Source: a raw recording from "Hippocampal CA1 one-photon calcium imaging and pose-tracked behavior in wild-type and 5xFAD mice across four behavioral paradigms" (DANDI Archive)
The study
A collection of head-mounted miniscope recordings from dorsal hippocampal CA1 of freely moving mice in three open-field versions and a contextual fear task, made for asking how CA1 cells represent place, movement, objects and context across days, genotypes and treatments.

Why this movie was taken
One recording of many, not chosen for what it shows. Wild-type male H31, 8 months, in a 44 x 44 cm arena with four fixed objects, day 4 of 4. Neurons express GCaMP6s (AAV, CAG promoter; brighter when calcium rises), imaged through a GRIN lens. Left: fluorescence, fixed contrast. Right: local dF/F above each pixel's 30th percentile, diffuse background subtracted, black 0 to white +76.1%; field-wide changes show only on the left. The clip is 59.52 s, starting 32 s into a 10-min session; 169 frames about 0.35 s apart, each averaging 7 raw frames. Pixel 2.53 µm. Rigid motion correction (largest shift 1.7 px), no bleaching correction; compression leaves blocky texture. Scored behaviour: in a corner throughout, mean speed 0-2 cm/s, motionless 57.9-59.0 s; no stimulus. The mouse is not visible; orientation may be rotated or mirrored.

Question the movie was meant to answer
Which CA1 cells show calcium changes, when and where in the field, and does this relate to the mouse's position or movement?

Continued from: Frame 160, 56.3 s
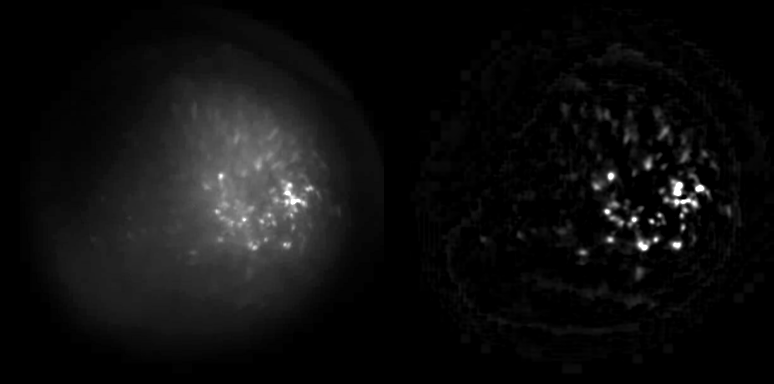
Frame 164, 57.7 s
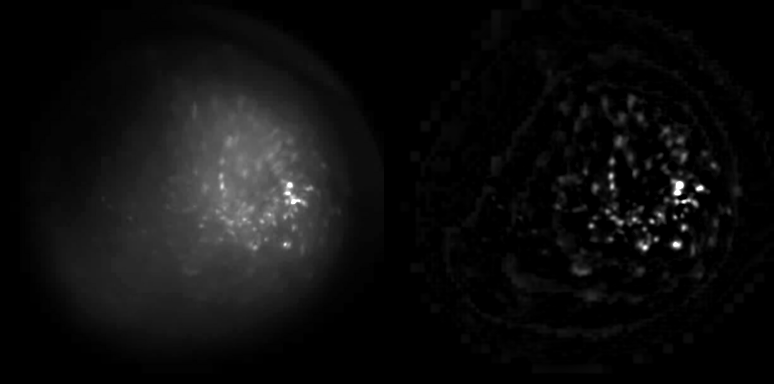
The burst recruited near 56 s winds down, leaving CA1 with a few strongly active neurons among many weakly raised ones. The central neuron dims step by step from 56.3 s, as do the inner chain and the low inner-side pair, as expected for GCaMP6s decay after firing slows. The touching pair on the edge group's upper inner side and the low cell below the group stay bright, so some firing there probably continues while the outer edge cell fades.

A few sources start late: a small cell on the inner side appears by 57.0 s, and a beaded line above and below the central neuron emerges by 57.4 s and is clear at 57.7 s. The beads could be separate small cells or a labelled process filling with calcium. However, many sources look finer at the same time, so a slight focus shift could also reveal them. Scored stillness begins only at 57.9 s, so this decline cannot be attributed to it.

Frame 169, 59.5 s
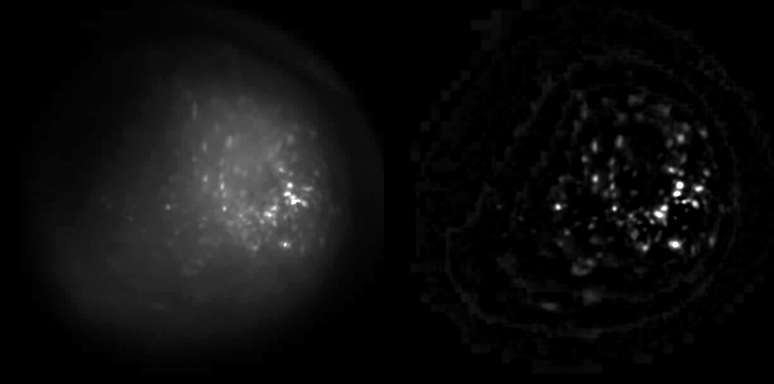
The CA1 network recruits cells while the mouse is scored as motionless (57.9–59.0 s), so locomotion is not needed to start this activity. By 58.1 s a cluster on the edge group's lower inner side brightens sharply; it holds the two adjacent neurons that burst together near 22 s. By 58.5 s a cell above the group, one far toward the inner side and an isolated neuron toward the sparse side join. The first two then fade, while the isolated neuron strengthens and holds. Another inner cell peaks near 59.2 s, and a cluster member brightens again at 59.5 s. The whole field darkens slightly as stillness begins, so a field-wide brightening cannot explain these rises. Staggered, widely spaced onsets fit several bursts, perhaps ripple-related, better than one volley.

The touching pair and low cell stay bright, probably through continued firing, as the low inner-side pair dims. The beads fade together, compatible with one labelled process or a focus shift.

Across the minute, subsets of cells take turns and some recur while the mouse stays in one corner. New signals are most frequent in the seconds with most movement, around 37, 44–48 and 54–58 s, yet also appear in stillness. Slight movement or arousal therefore probably modulates an ongoing, internally organised activity, with tissue shifts adding to some rises; place tuning remains untested.

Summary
Dorsal CA1 pyramidal neurons turn CA3 and entorhinal input into spikes. Each burst lets calcium in, and GCaMP6s reports it as a fast rise and slow fade; isolated signals here halve in about 1.8 s. In this mouse, staying in a corner at 0–2 cm/s, CA1 alternated between scattered single-cell firing and clustered recruitment of changing subsets. Neurons around the dense edge group joined over about 0.7 s near 6 s, and another set, partly cells active before, did so at 27.6–28.3 s. After a sparse phase (33–36 s), many sources brightened at 36.5 s, then an inner cluster near 38 s. Recruitment returned at 44–45 s, and the strongest and longest event held the edge group bright from about 47.5 to 52.4 s. Further sets followed near 56 and 58 s, the latter during scored stillness. Some neurons stayed bright for 7–14 s, at least one clearly through separate bursts. At 36.5 and 44.3 s, and also at 8.1 and 15.2 s, the whole field brightened by 8–9% in one frame step, so tissue or focus shifts or field-wide glow added to those rises. After 44 s the field stayed about 10% brighter, so late weak signals need care. Ripples could drive some events, but nothing here records them.

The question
The movie answers partly. It shows when and where calcium changes: mostly in compact sources on one side of the lens, especially the edge group, its inner neighbours and cells below, as the frames at 26.9, 38.6, 50.3 and 59.5 s show. That bias probably reflects expression and focus as well as activity. Position is not tested, because the mouse never left its corner.

Movement shows a modest link. The six 2-s periods with mean speed 2 cm/s (8–10, 36–38, 44–48 and 54–58 s) held 15–29 new rises each, against a median of 12 in the others. The rank correlation was 0.65, the highest of all 30 time-shifted alignments (p about 0.03), and 0.43 after removing frames with field-wide steps. Four of the six periods contain such a step, so movement of the tissue explains some of the link. A clip of the same mouse a day earlier leaned the same way (0.43), but clips of two other mice did not. New cells also switched on at 58.1–58.5 s during scored stillness, so locomotion was not needed.

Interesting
1. A cell low in the dense region stayed bright from 36.5 s to near 50 s and rose again near 53 and 54.6 s, and a neuron just below the edge group burst at about 17, 22, 28, 46 and 51 s. This could be repeated pyramidal bursting, interneuron firing or merged neighbours. I am fairly sure of the repeated rises, unsure of their cause. Source extraction, spike inference and cell-type-specific expression would test it.

2. The inner cluster of about 38 s was recruited again near 56 s: nine cells rose at both times against about three expected by chance. Two neurons above and below it also switched on in the same frame at both 41.5 and 56.0 s. They may belong to an assembly engaged when the mouse stirs, or reactivated in ripples. Confidence is moderate to low, with two events and possible shared glow. The similar rises at 36.5 and 44.3 s are weaker evidence, because both coincide with a field-wide step. Compare coactivity across the session with time-shuffled traces, then with fine movement and simultaneous ripple recordings.

3. Recruitment rose when speed rose slightly. In head-fixed mice, stationary animals that began whisking had about 70% fewer ripples, while place cells fired about 1.7 times more within their field (PMC13400744). The same could happen here, or movement could shift the focus. I am unsure which. Frame-by-frame pose, an accelerometer and a calcium-independent reference channel would separate them.

